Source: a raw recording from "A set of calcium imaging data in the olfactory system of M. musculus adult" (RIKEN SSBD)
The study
In vivo two-photon GCaMP imaging of the adult mouse olfactory system (sensory neurons, their axon terminals in glomeruli, and mitral/tufted cells), comparing activity during nasal airflow and during odors at several dilutions.

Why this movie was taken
It is one trial of a concentration series that also includes acetophenone 1:900, guaiacol 1:100 and 1:2700, and a blank. Here the odor is acetophenone 1:100 (inferred from the file label). The mouse is living and tracheotomized, with artificial sniffing, one cycle per 0.6 s (inferred). GCaMP3 (brighter when calcium rises) is in mitral/tufted cells, probably their dendrites in glomeruli (inferred). Both panels show the same 497 x 24 µm strip, 0.66 µm per pixel before 3x enlargement. Top: fluorescence, fixed contrast, lightly smoothed. Bottom: dF/F against the mean of 48-53 s, blurred by 4 µm: black no change, red +30%, yellow +80%, white +150% or more, blue -25%, cyan -50%. The 208 frames, 0.106 s apart (each the mean of 3 scans), cover 48.0-69.8 s of a 73 s recording. Stimulus times are not recorded; onset at about 55 s is inferred from other trials. No motion or bleaching correction; detector offset not subtracted, so small or strip-wide changes need caution.

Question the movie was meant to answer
Does calcium signal in this strip change during the odor trial or with the sniff cycle, and if so where, when and in which direction?

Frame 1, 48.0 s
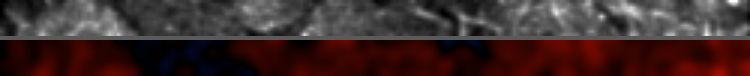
This strip probably crosses several olfactory-bulb glomeruli, where the axons of sensory neurons sharing one receptor type excite the apical dendrites of mitral and tufted cells. GCaMP3 in these output neurons reports calcium, which enters the dendrites during synaptic excitation and back-propagating spikes. Resting fluorescence shows rounded, finely textured territories, likely dendritic tufts, separated by dimmer gaps and crossed in places by thin bright processes, likely dendrites. Periglomerular and short-axon cells, unlabelled here, normally inhibit tufts within and between glomeruli, so an odor can raise calcium in some and lower it in others. Because the tracheotomized mouse has its nasal airflow driven artificially, each sniff may also excite sensory neurons mechanically, without odor. The trial asks how concentrated acetophenone alters that airflow-paced activity.

The system is now in its pre-odor state, about 7 s before the inferred onset. Calcium signal sits modestly above its 48-53 s mean along most of the strip, while a dim territory beside one bright tuft, and a small patch near the thin processes, sit slightly below. That could be one phase of the sniff cycle, in which tufts differ, but a small, nearly strip-wide offset could equally be slow drift or movement; one frame cannot separate them.

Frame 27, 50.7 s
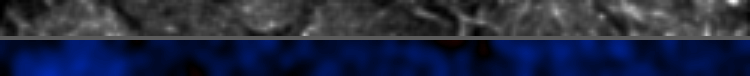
The output neurons' calcium is fluctuating quickly and reversibly before the odor, probably paced by the artificial sniffs. Most of the strip falls below its mean by 48.4 s, is higher at 49.8 and 50.3 s, and is low again at 50.7 s. The highs at 48.0 and 49.8 s and the lows at 48.9 and 50.7 s, each pair about 1.8 s apart, fit three 0.6 s sniffs. The back-and-forth makes slow drift, raised earlier, an unlikely main cause.

The dim territory beside the bright tuft keeps different timing: it rises at 49.4 s while its neighbours stay near or below their mean, then is mixed or slightly low when they are high. Its tufts may peak at a later sniff phase, perhaps because their sensory input arrives later or local inhibition delays them. This mismatch argues against a uniform brightness artefact, but sniff-locked tissue movement could still contribute. No sustained activation has begun.

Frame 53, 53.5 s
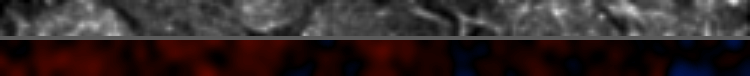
The output neurons are still cycling at 0.6 s before odor, and their tufts peak in a fixed order within each sniff. Calcium is low almost everywhere at 50.7, 52.5 and 53.1 s, times spaced by whole cycles. Tufts beyond the thin crossing dendrites are already raised at 52.1 s, about 0.2 s after a trough-like phase, while the opposite bright tuft is mixed; most are high by 51.7 s. At 51.2 s, slightly later in the cycle, the far tufts have fallen back, but the bright tuft and its dim neighbour remain slightly raised. Over the whole baseline the far tufts lead the bright one by about 0.07 s, the middle of the strip and the tufts just beyond the dendrites lead it by about 0.045 s, and the dim territory lags it by roughly 0.1 s with a weaker swing.

Sensory inputs with different mechanical sensitivity or latency, shaped by local inhibition, probably create these offsets. Sniff-locked sideways movement is below about 0.05 µm, far too small to cause them. Each rise reverses, so 53.5 s shows another modest peak, without sustained activation.

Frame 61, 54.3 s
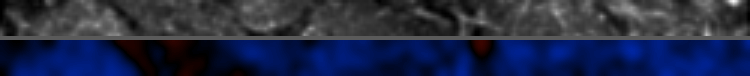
The output neurons are still following the presumed sniff rhythm, and the order within one cycle is now clearer. After the low at 53.8 s, tufts around and beyond the crossing dendrites rise modestly at 53.9 s, and the bright tuft is strongest at 54.0 s, about 8% above its mean. Its dim neighbour rises by only about 4% at 54.2 s, when nearly everything else has fallen. The dim territory's rises at 53.6 and 54.2 s are one 0.6 s cycle apart, strengthening its late phase. Its tufts probably receive later sensory drive or are held back by local inhibition.

Most tufts drop below their mean within about 0.2 s, which GCaMP3 can follow: its calcium unbinds with a half-time near 0.13 s at body temperature (PMC4630588). The falls therefore need no tissue movement to explain them. They suggest that calcium is cleared from the dendrites between sniffs.

At 54.3 s the strip is in another broad trough, with slight residual signal in the dim territory; no odor response is evident.

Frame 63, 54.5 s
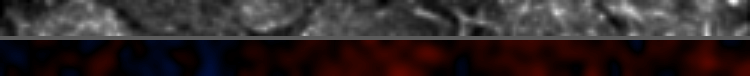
The output neurons are on the upswing of another presumed sniff, and their tufts recover in the same order as before. From the broad trough at 54.3 s, calcium first returns close to its mean from the middle of the strip outward past the crossing dendrites at 54.4 s, while the bright tuft stays low. By 54.5 s those leading tufts are about 5% above their mean, the bright tuft has only reached a mixed level, and its dim neighbour has slipped slightly below. This closely repeats the pattern one 0.6 s cycle earlier, at 53.9 s, so different tufts probably receive airflow-driven input, or are released from inhibition, at slightly different times.

The dark gaps between tufts swing less than the tufts themselves. A flicker in illumination would change all of them by the same fraction, so the rhythm probably belongs to the dendrites. The rise is no larger than earlier peaks, so it gives no evidence of an odor response.

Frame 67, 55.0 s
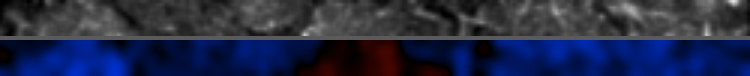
The output neurons have begun to break from their airflow rhythm: the territory in the middle of the strip rises while the rest stays in trough. The previous sniff's rise fades to near its mean by 54.7 s, and at 54.8 s calcium is low almost everywhere, including the dim territory, which should have shown its late rise. A trough is due at this point in the cycle, so that low alone is ordinary. At 55.0 s, however, the tufts beyond the crossing dendrites, which normally lead the recovery, remain about 10% below their mean. The bright tuft reaches about 13% below, only slightly deeper than its usual trough. The middle territory, before the dendrites, instead swings about 4% above.

This timing fits the inferred odor onset. Acetophenone may be starting to excite sensory neurons that feed the middle tuft, while its neighbours are inhibited or lose their usual drive; a change in airflow could do the latter. The middle rise is still no larger than earlier peaks, so it must persist to count as a response.

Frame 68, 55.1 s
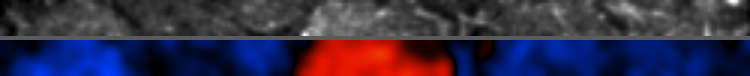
The output neurons of one glomerulus, in the middle of the strip, are now strongly activated. Their calcium climbs from about 4% to 30% above the mean in 0.1 s, well beyond any earlier sniff peak, so the hint at 55.0 s has become a probable odor response. The strong rise fills a territory about 70 µm wide, plausible for one glomerulus, and stops sharply at its borders. Its raw fluorescence brightens while its texture stays in place, making tissue movement an unlikely cause.

Sensory neurons whose shared receptor binds acetophenone probably release glutamate together here, depolarizing the whole set of tufts and opening calcium routes through synaptic receptors and voltage-gated channels. A corner near the crossing dendrites rises only weakly, perhaps because those processes lie outside the driven tuft.

The bright tuft and a small rounded territory beside the active one should now be recovering from their trough, but instead sink to about 15% below their means. Lateral inhibition or altered airflow drive could hold them down; this interval does not decide.

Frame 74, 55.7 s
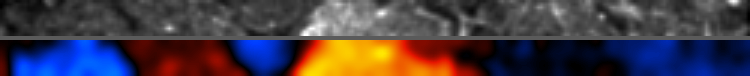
The middle glomerulus's output neurons now build calcium in two steps, so the odor response is holding and probably follows the sniffs. The tuft reaches about 46% above its mean at 55.2 s, slips to 33% by 55.4 s, then climbs to roughly 68% by 55.7 s. The two steep rises are about 0.5 s apart, close to one 0.6 s cycle. Each inhalation probably delivers a fresh burst of sensory glutamate before calcium has fully cleared, so the signals add. The quieter corner climbs to about 20%, and the border by the crossing dendrites begins to rise weakly.

The other territories diverge. The bright tuft and the small rounded territory deepen to about 20-24% below their means. Between them, the dim territory stays near its mean, then rises to 11% at 55.7 s, while tufts just past the dendrites recover toward their mean. In the blank trial the bright and rounded territories also sink by 10-20% around this time, so part of their fall probably comes from a change in the air stream. The far tufts fall about 10% here but rise in the blank, so their loss depends on the odor.

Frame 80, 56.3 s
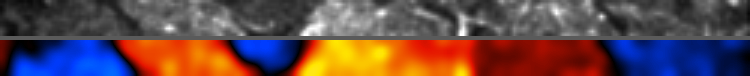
The output neurons of at least three territories have now joined the odor response, each peaking at its own phase of the sniff. The middle glomerulus dips to about 40% above its mean at 56.0 s, then regains roughly 70% by 56.3 s, one 0.6 s cycle after its last peak, which supports sniff-paced input. Tufts just beyond the crossing dendrites do the opposite, rising from their mean to about 21% above at 56.0-56.1 s, then easing. The dim territory crests at 26% near 55.9 s, sags, then climbs steeply to about 47% by 56.3 s. Such staggered timing is hard to explain by movement; later or weaker receptor drive and local inhibition probably delay some tufts.

The quieter corner by the dendrites climbs to about 35% with hardly any dip at 56.0 s, as the crossing dendrites beside it rise steadily too. It probably mixes processes of the middle tuft with those of the later circuit beyond.

The bright tuft and small rounded territory stay low throughout, and the far tufts sink to about 13-16% below, consistent with sustained, glomerulus-specific suppression.

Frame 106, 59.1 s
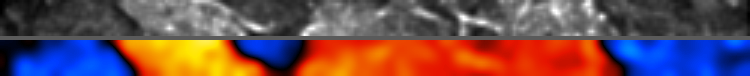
The output neurons are redistributing their odor response: the once-dim territory takes the lead while the middle glomerulus holds. Calcium crests in the once-dim territory climb from about 60% above its mean at 56.4 s to 86% at 57.1 s and 101% at 58.2 s, then stay near 100%. The middle crests remain at 70-73%, with lows of 41-48%, so this glomerulus is overtaken without clearly weakening. Weaker-affinity input that builds over sniffs, or release from inhibition, could recruit the once-dim territory.

Tufts beyond the crossing dendrites swing between about 20% and 45% above their mean, strongest near 57.8 s, and rise when the middle falls. The middle now peaks roughly 0.1 s earlier in the sniff than before odor, and the tufts beyond about 0.25 s later. Odor thus changes when each glomerulus fires within the sniff as well as how strongly.

The bright tuft holds about 22% below its mean, the small rounded territory 18% and the far tufts 20%. Their swing has shrunk from 7-8% to under 3%. In the blank trial the same territories keep swinging by 6-9%, so acetophenone, rather than the air stream alone, damps their airflow rhythm.

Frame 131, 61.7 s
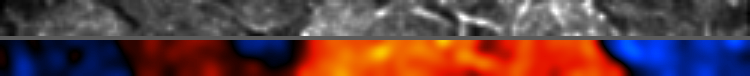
The output neurons of the once-dim territory are abruptly losing their odor response, while the suppression beside them lifts. Their calcium still crests at about 90% above its mean at 59.4, 60.0 and 60.7 s, then reaches only 55% at 61.2 s and falls to roughly 12% by 61.7 s. Over that last half second the bright tuft and small rounded territory recover from about 16% to 6-8% below their means, while the far tufts stay low. Acetophenone delivery is probably ending, withdrawing weaker-affinity input first: this territory is silent in the 1:900 trial, which still drives the middle one. Its collapse could also relieve its flankers of lateral inhibition, but in the blank trial they recover at about the same time without it.

The middle glomerulus weakens slightly, its crests falling from about 65% to 57% and its lows to just over 30%. Tufts beyond the crossing dendrites sink to about 10% at 59.9-60.5 s, when the middle is high, then climb to 38% by 61.6 s together with the crossing dendrites and quiet corner. This late surge, with the middle also high, breaks their opposed timing as the stimulus changes.

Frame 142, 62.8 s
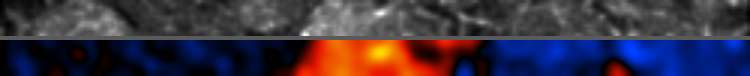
The output neurons' odor response is retreating to the core of the middle glomerulus. Calcium in the tufts beyond the crossing dendrites falls from about 36% above its mean to near 6% by 62.1 s, holds to 62.3 s, then sinks to about 10% below. The crossing dendrites dim with them, and so does the corner beside them, from roughly 50% to 20%, so this corner may belong partly to the neighbouring circuit. Texture stays largely in place, arguing against movement alone.

The middle core holds at roughly 42-63%, with crests at 62.1 and 62.8 s, about one sniff apart. If acetophenone is clearing, its higher-affinity receptors may outlast weaker ones; persistent local excitation is another possibility. The new low beyond the dendrites could be inhibition or lost airflow drive.

The bright tuft now swings again: about 10% low at 62.1 s, 7% above at 62.4 s, slightly low by 62.7 s. The small rounded territory moves with it. Their airflow rhythm is probably returning as drive recovers or inhibition lifts, while the far tufts remain suppressed.

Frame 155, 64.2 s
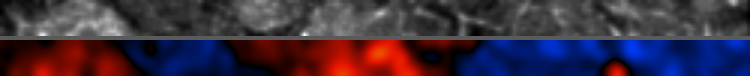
The output neurons of the bright tuft are back on the presumed airflow rhythm while the middle glomerulus's odor response keeps fading. Calcium in the bright tuft crests roughly 9-14% above its mean at 63.1, 63.6 and 64.2 s, about one sniff apart, and falls about 5% below between crests. The small rounded territory follows closely but a little more weakly, so inhibition has probably lifted from both, or their airflow drive has returned.

The middle tuft runs nearly opposite, high at 62.8 and 63.3 s when the bright tuft is low. Before odor the two peaked within 0.05 s of each other; now they are almost half a cycle apart. Its crests slide from about 60% to 48% and its lows from 36% to 25%, consistent with odor clearing, adaptation and slow calcium removal. Changed input latency or lateral inhibition could set the opposed timing. Fine structure is no sharper at the bright tuft's crests than at its troughs, so a focus shift is an unlikely cause.

The once-dim territory stays about 8% low, and tufts beyond the crossing dendrites remain about 10-16% below their means with only a weak rhythm. Recovery is therefore glomerulus-specific: inhibition or lost drive probably persists there.

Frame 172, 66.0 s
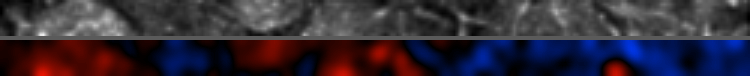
The middle glomerulus's output neurons are losing their odor response while still following the presumed sniff. Their calcium crests fall from roughly 41% above its mean at 64.5 s to 37% at 65.1 s and 28% at 65.7 s, and the lows between them sink from about 25% to 9%. Crests and lows decline together, so the sustained component is fading, probably through odor clearance, receptor adaptation and calcium removal.

The bright tuft and small rounded territory keep the opposite phase: both are about 7-14% high at 64.2, 64.9, 65.4 and 66.0 s. Tufts beyond the crossing dendrites stay below their mean but are shallower at these times, so a weak rhythm is returning there, probably as inhibition eases or airflow drive recovers. The tissue shifts sideways by little more than 0.1 µm, too little to create these opposed swings.

A small spot at the edge of the far tufts, on a bright process, stays about 10-20% high and pulses with the sniff. The same spot also stays raised late in the acetophenone 1:900 and guaiacol 1:100 trials but not in the blank, so it probably marks one dendrite with prolonged odor-evoked calcium.

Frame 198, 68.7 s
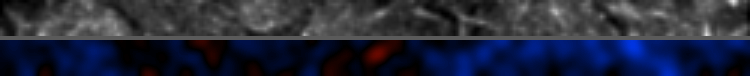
The middle glomerulus's output neurons have now largely lost their odor response, and the strip is returning toward its pre-odor rhythm. Calcium in this tuft still crests roughly 20-23% above its mean at 66.4 and 66.9 s, weakens to 14% at 67.5 s, then hovers between about 4% above and 7% below at 67.8-68.6 s. At 68.7 s, near the phase of its earlier highs, only a small core is raised, so this is more than a sniff trough. Odor clearance probably leaves too little receptor drive to sustain glutamate release, while residual calcium is removed.

Tufts beyond the crossing dendrites recover gradually: their sniff crests come close to their mean by 67.2 s and just above it at 67.8 and 68.4 s, together with the bright tuft, before both fall. Inhibition has probably eased, or airflow drive returned. Residual lows farther along suggest incomplete recovery.

The raised process at the edge of the far tufts loses its signal between 67.8 and 68.2 s, soon after the middle glomerulus, so its odor-evoked calcium is probably clearing too.

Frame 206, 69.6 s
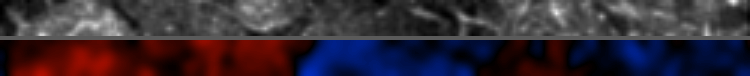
The output neurons are back under the presumed sniff rhythm, but not all glomeruli have returned to their pre-odor state. The bright tuft and small rounded territory crest together at 69.1 and 69.6 s, roughly 13% above their means, with a trough at 69.3 s. Between them, the once-dim territory stays slightly raised through that trough, as part of a slow climb from near its mean to about 7% above; its old late-phase pulse is not yet clear. Tufts just past the crossing dendrites now cycle around their mean again.

The middle glomerulus, which responded first, has lost its raised core and sinks about 6-10% below its mean at its neighbours' crests, with a sharp border against the small rounded territory. Before odor it peaked just ahead of them in the sniff, so it is not simply back at rest. Adapted receptors, depressed glutamate release or lingering presynaptic inhibition could be blunting its airflow drive or shifting its phase.

Far tufts cycle too, but mostly below their mean. In the blank trial they also end about 5% low, so drift or bleaching may account for much of this.

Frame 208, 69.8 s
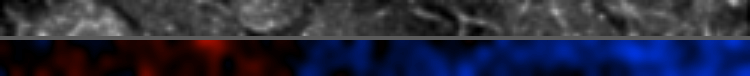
The output neurons enter the falling phase of another presumed sniff, and their glomeruli drop out in sequence, as they did before the odor. The far tufts and those just beyond the crossing dendrites fall first, the latter from just above their mean to slightly below it by 69.7 s and about 9% below by 69.8 s. The bright tuft falls later, from roughly 13% above to close to its mean, and the small rounded territory also weakens. The once-dim territory stays patchily about 4-7% above its mean; this is too short to tell its late sniff phase from a slow rise.

The middle glomerulus's low instead becomes slightly shallower while its neighbours fall, from about 10% to 5% below, so its opposed timing outlasts the odor response. Altered sensory drive or lingering inhibition could explain this.

The far tufts deepen to about 13% below their mean. With only part of a cycle left, the movie cannot separate a sniff trough from residual inhibition, drift or bleaching, so full recovery remains unproven.

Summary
Sensory neurons sharing one receptor excite mitral and tufted cell dendrites within a glomerulus, and interneurons restrain them within and between glomeruli. GCaMP3 reports the resulting dendritic calcium. From 48.0 to about 54.5 s, tufts swung by under 10% every 0.6 s, with the far tufts earliest and the once-dim territory latest in each sniff. Near 55.0 s the pattern broke. The middle glomerulus surged, reaching about 70% above its mean by 55.7 s, probably driven by acetophenone. The once-dim territory and tufts beyond the crossing dendrites joined later, while the bright tuft, small rounded territory and far tufts fell about 20% below theirs. The once-dim territory led from about 57 s, with crests near 100%, then collapsed between 60.7 and 61.7 s. Tufts beyond the dendrites surged briefly at 61.6 s and were below their mean by 62.8 s. The bright tuft regained its rhythm from about 62 s. The middle response held its crests to about 58.7 s and faded by 67.8-68.3 s; by 69.8 s recovery was still incomplete.

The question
Yes: calcium signal changes during the trial, in both directions and by territory. The frame at 56.3 s shows strong rises in the middle and once-dim territories, a weak rise beyond the dendrites, and lows in the flanking and far tufts, none of it present at 54.5 s. The blank trial has none of the large rises. It does show the bright and rounded territories falling by about 14% between 55.5 and 61.6 s, so much of their suppression here may come from the air stream. The far tufts rise in the blank, so their fall depends on the odor.

It also changes with the sniff cycle. The period is 0.60 s, the same order of tufts recurs in four trials, and neither sideways movement nor a change in sharpness accounts for it. Airflow was not recorded, so the link to sniffing remains inferred, and a small axial shift cannot be fully excluded. During odor the rhythm almost vanishes in suppressed tufts, though not in the blank.

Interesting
1. The once-dim territory responded later than the middle glomerulus but stopped several seconds sooner. It is silent at acetophenone 1:900, which still drives the middle one, so weaker affinity is a likely cause. I am confident of the order and fairly confident of the cause. Imaging sensory terminals across the dilutions, with odor timing recorded, would separate input from bulb circuitry.

2. Suppressed tufts lost their rhythm. Lateral inhibition is one explanation, but in other recordings suppressed mitral and tufted cells nearly always showed reduced glutamate input too (PMC8059884), which favours lost sensory drive. I am confident the damping is odor-linked, unsure of its source. Imaging glutamate and calcium together in these tufts, with blank airflow subtracted, would test it.

3. Odor shifted timing within the sniff. The middle glomerulus peaked about 0.05 s before the bright tuft at baseline, roughly 0.15 s before it during odor, and nearly opposite to it afterwards, while tufts beyond the dendrites moved about 0.25 s later. Changed receptor latency, adaptation or presynaptic inhibition could do this. I am confident of the shifts, less of the cause; recorded airflow and repeated trials would test it.

